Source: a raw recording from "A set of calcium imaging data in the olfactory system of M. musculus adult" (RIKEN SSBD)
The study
In vivo two-photon GCaMP imaging (Olympus FV1000) of the adult mouse olfactory system: sensory neuron cell bodies, their axon terminals in glomeruli, and mitral/tufted cell dendrites and cell bodies. The collection was made to compare activity during nasal airflow (natural breathing, artificial sniffing or continuous flow) and during odors at several dilutions.

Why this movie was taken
It is one recording of many, listed as ongoing activity with no odor, in mitral/tufted cell dendrites in olfactory bulb glomeruli of an anesthetized mouse. The indicator is GCaMP3, brighter when calcium rises. Both panels show the same 402 x 167 µm field (0.99 µm per pixel, enlarged 2x). Top: fluorescence in gray, fixed contrast, lightly smoothed. Bottom: dF/F against the whole-movie mean, 5 µm blur: black no change, red to yellow to white increase, blue to cyan decrease. 140 frames, 0.143 s apart, cover 9.9 to 29.7 s of a 122 s recording. The record gives about 28 Hz for strip scans; whether frames were averaged or skipped here is not stated. Airflow condition and sniff times are unknown; no breathing trace is supplied. Motion, bleaching and detector offset are uncorrected, so brightness shifts may not all be calcium, and weak dF/F patches may be noise.

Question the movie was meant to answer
Without a listed odor, does calcium signal in mitral/tufted cell dendrites change over time, and if so where and with what timing across the field?

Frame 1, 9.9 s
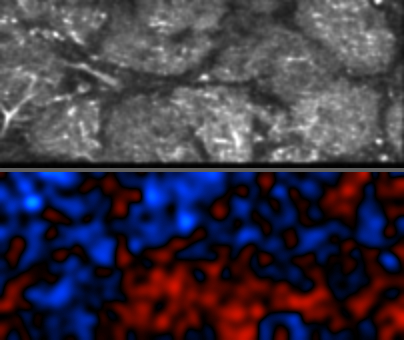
Mitral and tufted cells, the olfactory bulb's output neurons, fill these glomeruli with their GCaMP3-loaded apical tufts. Each rounded, finely textured territory is probably one glomerulus or part of one. The darker seams between them presumably hold juxtaglomerular cell bodies and vessels with little indicator, and the bright forked process at the left edge looks like a dendritic trunk or branch.

From other work, sensory axons carrying the same receptor type converge on a glomerulus and release glutamate onto these tufts, while local interneurons shape the response. Sister mitral and tufted cells share that input, so a glomerulus can brighten as a unit. Nasal airflow can drive some sensory neurons mechanically, and bulb circuits are also spontaneously active, so calcium may fluctuate without an odor. The recording asks where and when that happens.

At this moment calcium appears modestly uneven across the field. The adjoining tufts in the lower middle sit slightly above their own movie mean, and the upper-left and upper-middle glomeruli slightly below theirs. The coherence across neighboring tufts hints at shared activity, but tissue movement or drift could contribute, and the small scattered patches may be noise. One frame cannot say whether calcium is rising or falling, and brighter resting tufts need not be more active, since indicator content also differs.

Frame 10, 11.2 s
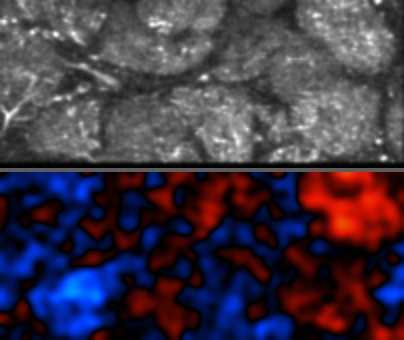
Individual glomeruli fluctuate as units, and already in a fast rhythm. The upper-left tufts rise at 10.0, 10.3, 10.8 and 11.0 s and fall below their mean between most of these; the upper-right tufts rise at 10.5, 10.8 and 11.2 s, each time filling their territory and stopping close to its border. A cycle of about 0.34 s fits both, with different phases, although ten samples cover fewer than four cycles.

Nasal airflow is the likely pacemaker. In other anesthetized mice, breathing repeats about every 0.41 s and calcium in many mitral and tufted cells follows it without odor (PMC7378796). Swings of about a tenth of the brightness are not too quick for GCaMP3, which at body temperature releases calcium with a half-time near 0.13 s in solution (PMC4630588). With no breathing trace, the link remains an inference.

The lower-left tufts stay 2 to 13% below their mean throughout, suggesting a slower low calcium state on which the same fast swing rides. The dimmer lower-middle glomerulus brightens alone by about 12% at 10.0 s and is back near its mean by 10.3 s, as a brief burst in sister dendrites would do.

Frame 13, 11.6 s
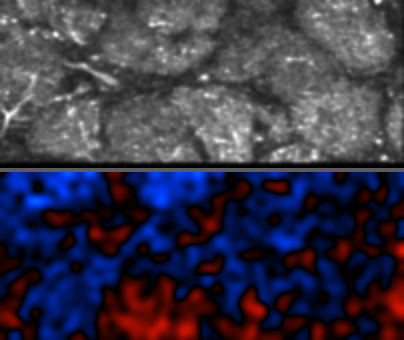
The glomerular rhythm continues, and its speed suits breathing-paced calcium. The upper-right tufts fall from about 10% above their mean at 11.2 s to near it at 11.3 s, rise again at 11.5 s and are back near the mean at 11.6 s, so two peaks are again about a third of a second apart. A small partial decline in 0.14 s is within reach of GCaMP3; the indicator need not empty between breaths, because the tufts only swing around a calcium level that stays raised.

Tissue movement explains this poorly. The field hardly shifts between frames, the whole upper-right territory brightens together, and the glomerulus below it stays nearly level. Movement through focus should instead alter isolated bright spots and borders everywhere.

The lower-left tufts dip to 10% below their mean at 11.2 and 11.5 s, when the upper-right tufts are high, and ease between, so they follow the same rhythm at a different phase around a low baseline. The dimmer lower-middle tufts end about 4% above their mean after being low at 11.5 s.

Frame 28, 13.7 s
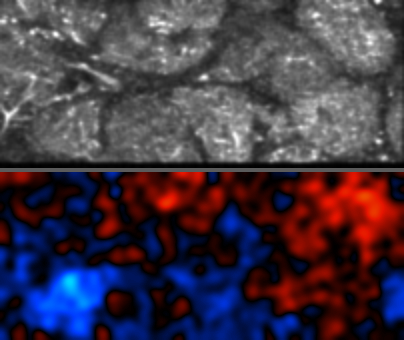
The shared rhythm misses its beat here, the main event of the interval. The upper-left, upper-middle and upper-right tufts sag together from 11.9 to 12.2 s, when the upper-middle tufts reach 16% below their mean, and rise again only at 12.3 to 12.5 s. Afterwards every strongly rhythmic glomerulus is shifted by about a third of a cycle, together. A late breath would do this: calcium keeps draining until the next airflow-driven input arrives. One common driver is therefore likely, rather than independent bursting.

Just before, at 11.8 s, the dimmer lower-middle glomerulus lights up alone to 12% above its mean, sharply bounded, and is below its mean by 12.0 s. That resembles a brief burst shared by its sister dendrites.

The lower-left tufts stay below their mean at every step, swinging between about 3 and 14% below it, so a low calcium state with a superimposed rhythm persists. The upper-right tufts alternate from 12.3 to 13.7 s, peaking at 12.5, 13.0, 13.3 and 13.7 s, rather than climbing steadily.

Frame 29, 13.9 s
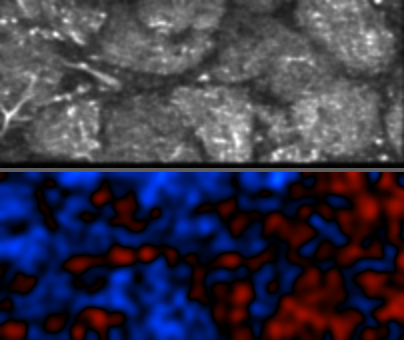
The tufts turn over together within one 0.14 s step, as neighboring glomeruli pass through different phases of the same rhythm. The upper-left and upper-middle tufts drop from near or above to about 4% below their mean, the upper-right tufts lose most of a 10% elevation, and the lower-left glomerulus climbs from 13% below its mean to nearly level. Calcium draining from one set of sister dendrites while airflow-driven input refills another would look like this.

Fine bright dendrites fade with their own glomerulus, as expected when they carry the indicator over a fainter background haze; such sharpening is not by itself a sign of focus change. The poorly labelled seam beneath the upper-middle tufts changes by about 1%, within its noise.

The lower-left recovery matches the peak of its fast cycle, so it does not by itself end the low calcium state. The lower-right tufts hardly join the rhythm and stay only 2 to 3% above their mean, close to noise.

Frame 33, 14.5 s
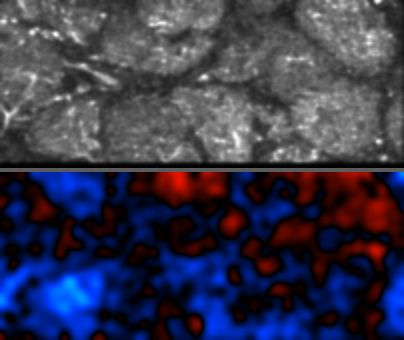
The lower-left glomerulus keeps its low calcium state under the rhythm. Its tufts are 7% below their mean at 14.0 s, ease to 5% below at 14.3 s and reach 12% below at 14.5 s, so the near-recovery at 13.9 s was one peak of a cycle. Weak sensory drive or local inhibition could hold the baseline down, while breathing-paced input probably lifts it briefly.

The upper-middle tufts jump to 13% above their mean at 14.0 s, return close to it by 14.2 s and partly rise again by 14.3 to 14.5 s. Rise and partial decline at that pace fit a breath-by-breath input reported by GCaMP3. The upper-right tufts dip at 14.3 s and rebound one step later, out of step with the upper-left tufts, which are up at 14.3 s and down at 14.5 s.

The lower-right tufts lose a 3% elevation over about half a second. That would suit calcium clearance, but it is barely above noise.

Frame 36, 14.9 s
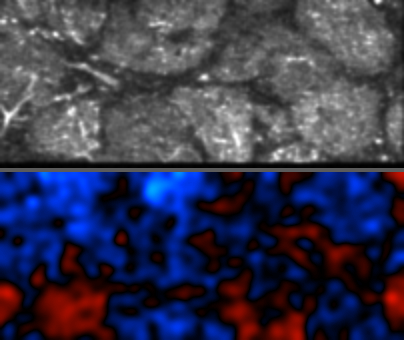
The tufts show fast, opposing swings that belong to one rhythm of about three cycles a second. The lower-left glomerulus goes from 12% below its mean at 14.5 s to 1% above at 14.6 s, down to 8% below at 14.7 s and up to 5% above at 14.9 s; the upper-middle tufts do the reverse, ending 11% low. With about two and a half samples per cycle, a smooth oscillation looks like this alternation.

Part of the opposition is scan timing. Within single glomeruli the peak appears progressively earlier toward the lower edge, as expected if the field is scanned line by line and the lower tufts are sampled almost 0.1 s after the upper ones. The lower-left and upper-left glomeruli may therefore peak only about 0.03 s apart, so reciprocal inhibition is not needed.

Bright processes gain contrast as their own glomerulus brightens, consistent with calcium in labelled dendrites. The lower-left cycle now crosses its mean rather than staying below it, so its low baseline may be lifting.

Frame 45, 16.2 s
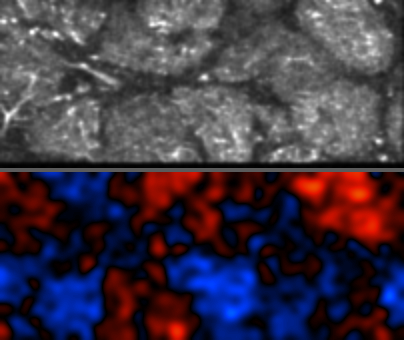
The lower-left glomerulus leaves its low state. Averaged over several cycles its tufts now lie close to their mean, after sitting about 8% below it at the start, while the fast swing continues around the new level: raised at 14.9 and 15.6 s, low at 15.5 and 16.2 s. Its border stays sharp while neighboring baselines change much less, so recovered sensory drive or relief from inhibition could raise calcium in this one unit, although slow focal drift is not excluded.

The upper-right glomerulus does not climb gradually. Its tufts jump to 7% above their mean at 15.5 s, fall to 1% below, rise at 15.7 s, dip at 16.0 s and reach 9% above at 16.2 s, each step a phase of the breathing-paced rhythm. Its fine spots brighten with it, as labelled dendrites should.

The dimmer lower-middle tufts, only weakly rhythmic, are up at 15.3 s and stay mostly 1 to 7% above their mean to the end. That slower, modest elevation could be summed spontaneous firing.

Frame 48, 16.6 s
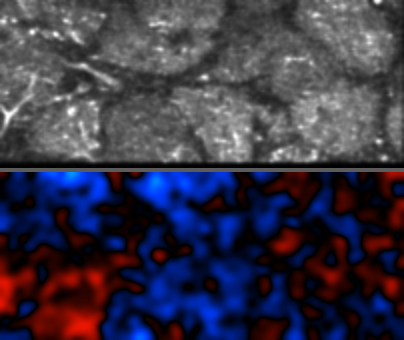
Neighboring glomeruli keep cycling with fixed offsets. The upper-right tufts go from 9% above their mean at 16.2 s to 1% above, back to 5% and to 1% below by 16.6 s. The lower-left glomerulus is low at 16.2 and 16.5 s and raised by 6 to 7% at 16.3 and 16.6 s, and the upper-middle tufts run nearly opposite, between 7% above and 9% below. Each glomerulus keeping its own phase fits sister dendrites sharing one receptor's input, with airflow reaching or exciting sensory neurons at different moments and local inhibition shaping the timing. Line-by-line scanning exaggerates the apparent upper-lower opposition.

A bright process inside the lower-left glomerulus brightens with each rise while isolated spots between glomeruli barely change, so calcium is a better explanation than tissue rocking through focus.

The brighter lower-middle glomerulus swings less and stays 4 to 8% below its mean, so a slower low calcium state is possible there. Its dimmer neighbor slips from 3% above to 4% below in about 0.4 s, close to noise.

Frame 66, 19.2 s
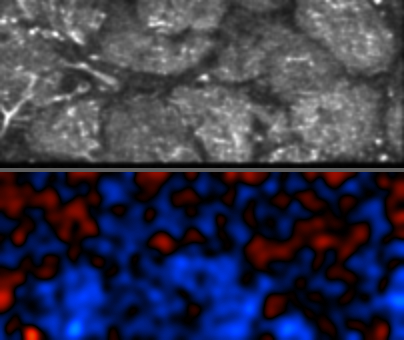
The rhythm runs through this interval unbroken at about 2.9 cycles a second, with stable offsets between glomeruli. It modulates the upper-left and upper-middle tufts by about 8% around their mean, the lower-left by 5% and the upper-right by 4%, while the lower-right glomerulus scarcely follows it. Such selectivity fits receptor-specific inputs with different sensitivity to airflow and argues against the whole tissue moving.

The upper-right tufts do not decline slowly: they are raised at 17.4, 17.7, 17.9 and 18.2 s and low at 17.3 and 18.0 s. The upper-left and lower-left tufts are raised together at 17.0 and 17.3 s, because they are offset rather than true opposites.

The brighter lower-middle glomerulus stays mostly a few percent below its mean, reaching 9% below at 18.9 s. Its low average could reflect weak drive, inhibition or a quiet baseline, with drift possible. The lower-right tufts rise by about 6% at 17.9 s and are back by 18.3 s, a brief event outside the rhythm in a glomerulus that otherwise changes little.

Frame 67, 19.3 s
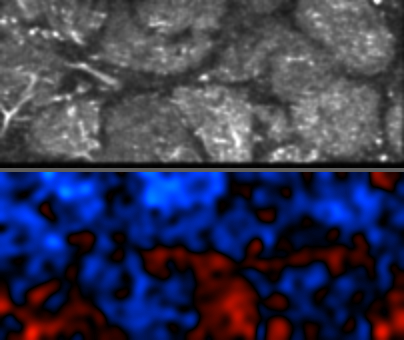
The brighter lower-middle glomerulus goes from 6% below to 4% above its mean in one 0.14 s step, while the upper-left and upper-middle tufts fall to 10 to 12% below theirs. This glomerulus peaks in nearly the same phase as the lower-left, which also rises, so both are on the upstroke while the upper glomeruli sit in their trough. Breathing-paced bursts in different sets of sister dendrites would produce this split, with scan timing adding to the apparent upper-lower contrast.

The increase follows this glomerulus's outline and leaves its dimmer neighbor 5% low, as expected if each unit has its own input. Its bright process brightens with the surrounding tuft, consistent with calcium in a labelled dendrite.

The weak low baseline suggested for this glomerulus is not settled by one upstroke. Its deepest points are rhythm troughs added to a slower deficit of only 2 to 3%, which could be low drive or slow drift.

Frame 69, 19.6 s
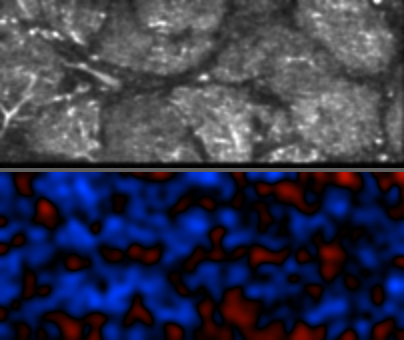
The mitral and tufted tufts complete another cycle of the rhythm. The upper-left and upper-middle tufts go from 10 to 12% below their mean at 19.3 s to 7 to 9% above it at 19.4 s; by 19.6 s the upper-left are again 8% below, the upper-middle about 3% below. The return is fast, but each glomerulus has repeated it for many cycles at the same offset from its neighbors, as breathing-paced input filtered by GCaMP3 should; the upper-left drop here is among the larger ones.

The lower-left glomerulus slips from 1% above to 4% below its mean at 19.4 s and stays there, a small change because sampling catches it near mid-cycle.

The brighter lower-middle tufts ease from 4% to 2% above their mean and then to the mean over about 0.3 s, a change too small to separate from noise. Their dimmer neighbor stays 2 to 5% low and follows the rhythm only weakly, so low drive, inhibition or drift could apply there. Elsewhere the remaining small patches are near noise level.

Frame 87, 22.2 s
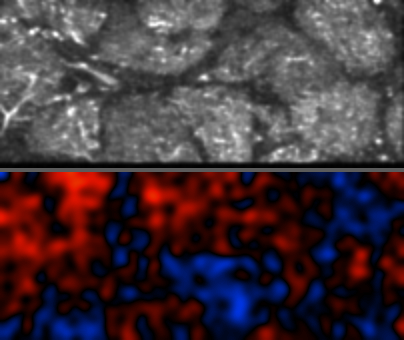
The tufts around the forked dendrite produce their largest single swing, but it is one strong beat rather than a slow burst. They go from 6% below their mean at 20.3 s to 11% above at 20.4 s, fall to 4% above at 20.6 s and 3% below at 20.7 s, and keep cycling afterwards. The increase stops at the diagonal border with the lower-left glomerulus, as input confined to one glomerulus should. The forked dendrite brightens in step with these tufts, so the rhythm is probably present in the process itself.

The second rise at 22.2 s coincides with rises in the upper-left and upper-middle tufts, which peak at similar times in the cycle. The upper-middle tufts are low at 20.0, high at 20.9, low at 21.7 and high at 22.2 s, with several unremarked reversals between; the lower-left tufts cycle with their own offset.

The brighter lower-middle tufts, 4% below their mean at 22.2 s, are in a trough after standing 8% above at 21.0 s.

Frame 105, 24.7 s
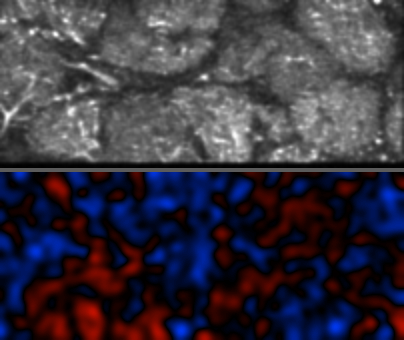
A broader, slower calcium event rides on the rhythm at 22.6 to 23.0 s. The upper-middle tufts below the poorly labelled gap stay 4 to 8% above their mean for about half a second, and the adjoining tufts toward the right, and the dim zone above them, rise with them. Activity spreading through several glomeruli, or diffuse dendrites out of focus, could contribute.

The upper-middle tufts probably belong to two glomeruli. Those above the gap swing by about 8% every cycle, as at 22.6 s (16% above) and 23.4 s (13% below), while those below it follow the rhythm by only about 2%. The sharp change at the gap suggests separate sensory inputs.

The brighter lower-middle glomerulus lights up sharply at 23.1 s, 12% above its mean within its outline, and is near the mean one step later. The lower-left glomerulus peaks at 23.4, 24.1 and 24.4 s, its peaks growing to 13 to 15%, so its baseline is rising. The upper-right tufts cycle too, raised at 22.6, 22.7 and 23.0 s and low at 23.4 and 23.9 s.

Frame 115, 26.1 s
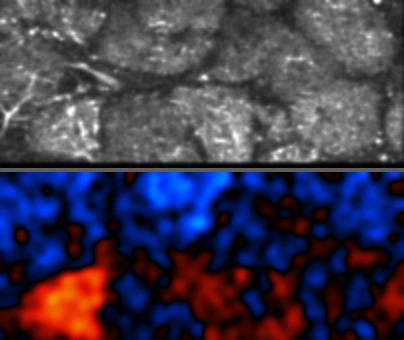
The lower-left glomerulus is now strongly active at every beat. Its tufts peak at 24.9, 25.1, 25.6, 25.9 and 26.1 s, 8 to 18% above their mean, and drop to 1 to 2% below or above it between most of these, so the rise is a train about a third of a second apart, not two bursts a second apart. Its average over several cycles stands about 7% above its mean, against 8% below at the start of the excerpt. Growing sensory drive or falling inhibition in this glomerulus could lift calcium while the breathing rhythm continues; drift through focus is possible, but the border stays sharp and neighboring glomeruli hardly change level.

The upper-middle tufts above the gap are high at 25.0 and 25.3 s and low at 25.1 and 26.1 s, their own phase of the same cycle. Near 25.7 to 26.0 s the upper-left swings become small. Processes in the lower-left glomerulus brighten at 26.1 s with the tuft around them, as labelled dendrites should.

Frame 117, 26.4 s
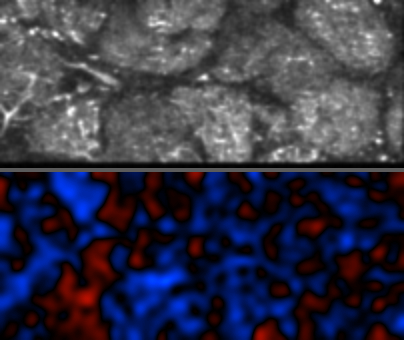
The lower-left glomerulus comes off its peak, from 18% above its mean at 26.1 s to 8% at 26.3 s and 4% at 26.4 s. Halving in each 0.14 s step is close to the 0.13 s unbinding half-time of GCaMP3 in solution at body temperature (PMC4630588), so sister dendrites clearing calcium between breaths could give it, although three samples do not define a decay.

At 26.3 s the upper-left, forked-dendrite and upper-middle tufts rise to 5 to 10% above their mean while the lower-left is still raised; by 26.4 s the upper-left tufts are 7% below. The glomeruli are therefore offset in a shared cycle, and sampling catches the lower-left tufts falling as the upper tufts peak. Bright spots in the upper-middle tufts brighten with them, as their own indicator predicts.

The dimmer lower-middle tufts become more uniformly low, from 1 to 5% below their mean, which could be weak drive, inhibition or drift.

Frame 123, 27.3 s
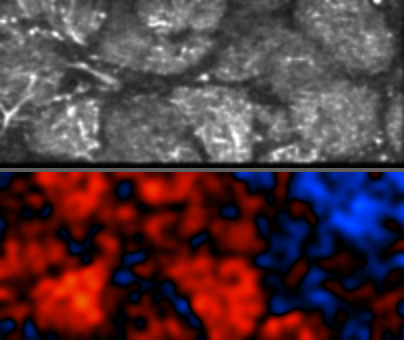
The lower-left glomerulus keeps beating around a raised level: 11% above its mean at 26.6 s, 3% at 26.7 s, 12% at 26.9 s, 1% at 27.0 s, then 9 and 14% at 27.1 and 27.3 s. It never falls clearly below its mean, so a higher calcium baseline carries the breathing-paced swing. The upper-left and upper-middle tufts peak at 27.0 s, when the lower-left is near its mean, and fall at 26.9 and 27.1 s.

At 27.3 s the upper-left, upper-middle, lower-left and brighter lower-middle tufts are all 5 to 14% above their mean while the upper-right tufts are 7% below, and a weaker version occurs at 26.6 s. This is the moment in the cycle when the left and middle glomeruli overlap and the upper-right, which peaks last, is in its trough. Different receptor inputs reaching threshold at different times after each inhalation would give that order. The bright process in the lower-middle glomerulus brightens with its own tuft.

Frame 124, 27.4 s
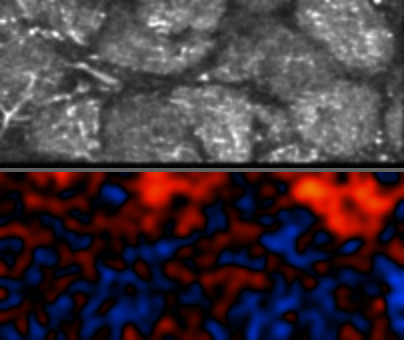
The cycle moves on, and the upper-right glomerulus takes its turn. Within one 0.14 s step its tufts go from 7% below to 10% above their mean, while the lower-left tufts fall from 14% above to 1% below, the brighter lower-middle from 11% above to 1% below, and the upper-left from 11% to 3% above. The upper-right tufts have been the last to peak in each cycle, about 0.1 s after the upper-left ones, so this reads as the next phase of airflow-driven input rather than an isolated burst.

The lower-left drop is steep for GCaMP3 alone, and some noise or slight movement may add to it. Yet only tufts in the rhythm change much, and the fine spots brightening in the upper-right and dimming in the lower-left follow their own glomeruli, so a tilt of the tissue is not needed.

The upper-middle tufts above the poorly labelled gap stay about 10% above their mean, which fits their peak falling between those of the upper-left and upper-right.

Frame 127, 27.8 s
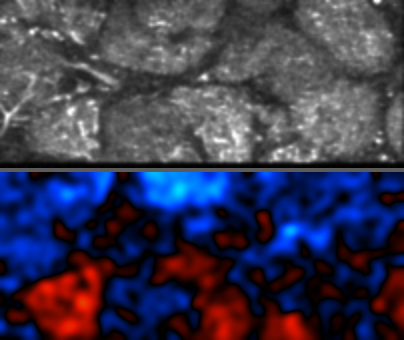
The upper-middle tufts above the poorly labelled gap reach their deepest trough, 17% below their mean at 27.8 s, after 7% below at 27.6 s and 3% below at 27.7 s. They remain a rhythmic glomerulus, so the elevation at 27.4 s was one beat and not a lasting change. The lower-left glomerulus is 9% above its mean at 27.6 s, 3% below at 27.7 s and 10% above at 27.8 s, and the upper-left tufts are low, raised and low at the same times. The repeated pattern fits sister dendrites driven once per breath, each glomerulus at its own phase, with scan timing exaggerating the opposition.

The upper-right tufts lose their elevation in one step, hover near their mean and are 6% below it by 27.8 s.

The dim tufts just below them, right of centre, do something slower: they stay 4 to 8% below their mean at each of these three steps, centered on one short bright process. Weak drive or inhibition could hold calcium down there, but slow drift of that process out of focus would look the same.

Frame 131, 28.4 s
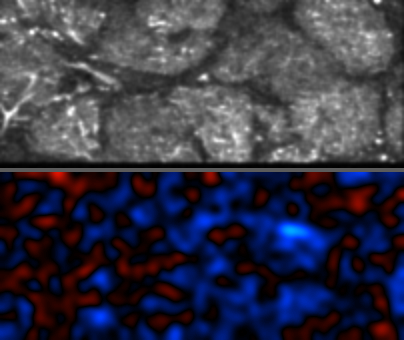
The dim tufts right of centre, just below the upper-right glomerulus, now show the most persistent local deficit. They stay 3 to 8% below their mean at every step from 27.8 to 28.4 s while their neighbors cycle, and by the end the weak low signal spreads somewhat around it. Low sensory drive or local inhibition could keep calcium down in a subset of these dendrites. Slow focal drift, or a quiet baseline before or after activity, would look the same, and the deficit centers on one short bright process rather than filling the territory.

Elsewhere the breathing-paced rhythm continues. The upper-left tufts are raised at 28.0 s, 4% low at 28.1 s, raised at 28.3 s and only slightly raised by 28.4 s. At 28.3 s the left tufts are raised while the upper-right are 5% low, the same phase of the cycle as at 27.3 s. The lower-left elevation, 4 to 7% through 28.3 s, drops to 1% in one step as its labelled processes dim with it.

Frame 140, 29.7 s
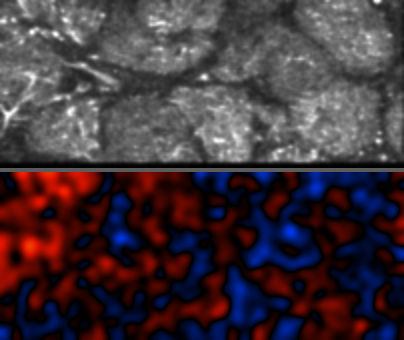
The lower-left glomerulus produces its strongest peak, and the rhythm continues to the end. Its tufts jump from 1% to 19% above their mean at 28.6 s, ease to 5% at 28.7 s, return to 17% at 28.8 s, then 9 and 3%, 12% at 29.3 s, 2%, 8% at 29.6 s and 1% by 29.7 s. This is a train of beats, not one elevation held for 0.8 s, but it stays above the movie mean throughout, so a raised calcium baseline persists beneath it. Stronger sensory drive or less inhibition in this one glomerulus would explain both the sharp border and the high average.

The upper-left tufts swing between 6% below and 10% above their mean at their own phase.

The dim tufts right of centre reach 9% below their mean at 28.6 s and recover to about 3% below. Because the loss centers on a short process, slow focal drift remains a likely cause.

Glomerulus-wide calcium rhythm therefore occurs without a listed odor, at about 2.9 cycles a second, the pace of breathing; only the missing breathing trace leaves its driver unproven.

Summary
Mitral and tufted cells gather sensory input through apical tufts packed into glomeruli. From other work, sister cells share one receptor type's axons, so calcium can change glomerulus by glomerulus. Here, without a listed odor, many glomeruli oscillated at about 2.9 cycles a second throughout. The upper-left and upper-middle tufts swung by about 8% around their mean, the lower-left by 6%, and the forked-dendrite, upper-right and brighter lower-middle tufts by 4 to 5%; the lower-right scarcely took part. Each glomerulus kept its own phase, and the swing stopped at its border. Around 12.0 s the upper glomeruli sagged together and all strongly rhythmic glomeruli resumed about a third of a cycle shifted, as after a late breath. Tissue movement explains this poorly: the field barely shifted and isolated bright spots between glomeruli hardly changed. More slowly, the lower-left baseline rose from about 8% below its mean to 7% above. Brief single-glomerulus flashes also occurred, as at 11.8 s in the dimmer lower-middle glomerulus and 23.1 s in its brighter neighbor.

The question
Yes: dendritic signal changes without a listed odor, and most of the strong change is a shared rhythm with glomerulus-specific size and timing. At similar scan height the upper-left tufts peak first, the upper-middle about 0.03 s later and the upper-right about 0.1 s later. The lower-left and brighter lower-middle appear about 0.1 s before the upper-left, but line-by-line scanning probably accounts for most of that lead, so their apparent opposition is not inhibition by itself. Breathing is the likely driver: in other anesthetized mice sniffs repeat about every 0.41 s and mitral and tufted calcium follows them without odor (PMC7378796). GCaMP3's unbinding half-time of about 0.13 s in solution at body temperature (PMC4630588) permits swings this small. Without a breathing trace the link stays unproven, and at seven frames a second a faster rhythm could in principle be disguised as this one.

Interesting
1. Glomeruli share one rhythm but peak at different moments, spread over about 0.1 s or more. Receptor types may differ in sensitivity to airflow, with local inhibition shaping phase. Confidence that the rhythm is mostly calcium is moderate to high, that airflow drives it moderate. Recording respiration, blocking one nostril and scanning faster would test both; a calcium-insensitive red protein would exclude motion.

2. The lower-left baseline climbed about 16% over the excerpt while its neighbors mostly stayed within a few percent. Increased drive or reduced inhibition in one glomerulus could do this. Confidence is moderate, because slow focal drift is not excluded; the full 122 s with a z-reference would show whether it reverses.

3. Upper-middle tufts above the poorly labelled gap follow the rhythm strongly, those below it by only about 2%. The gap probably separates two glomeruli with different inputs. Confidence is moderate to high. A z-stack with periglomerular nuclei labelled, plus an odor panel, would test it.

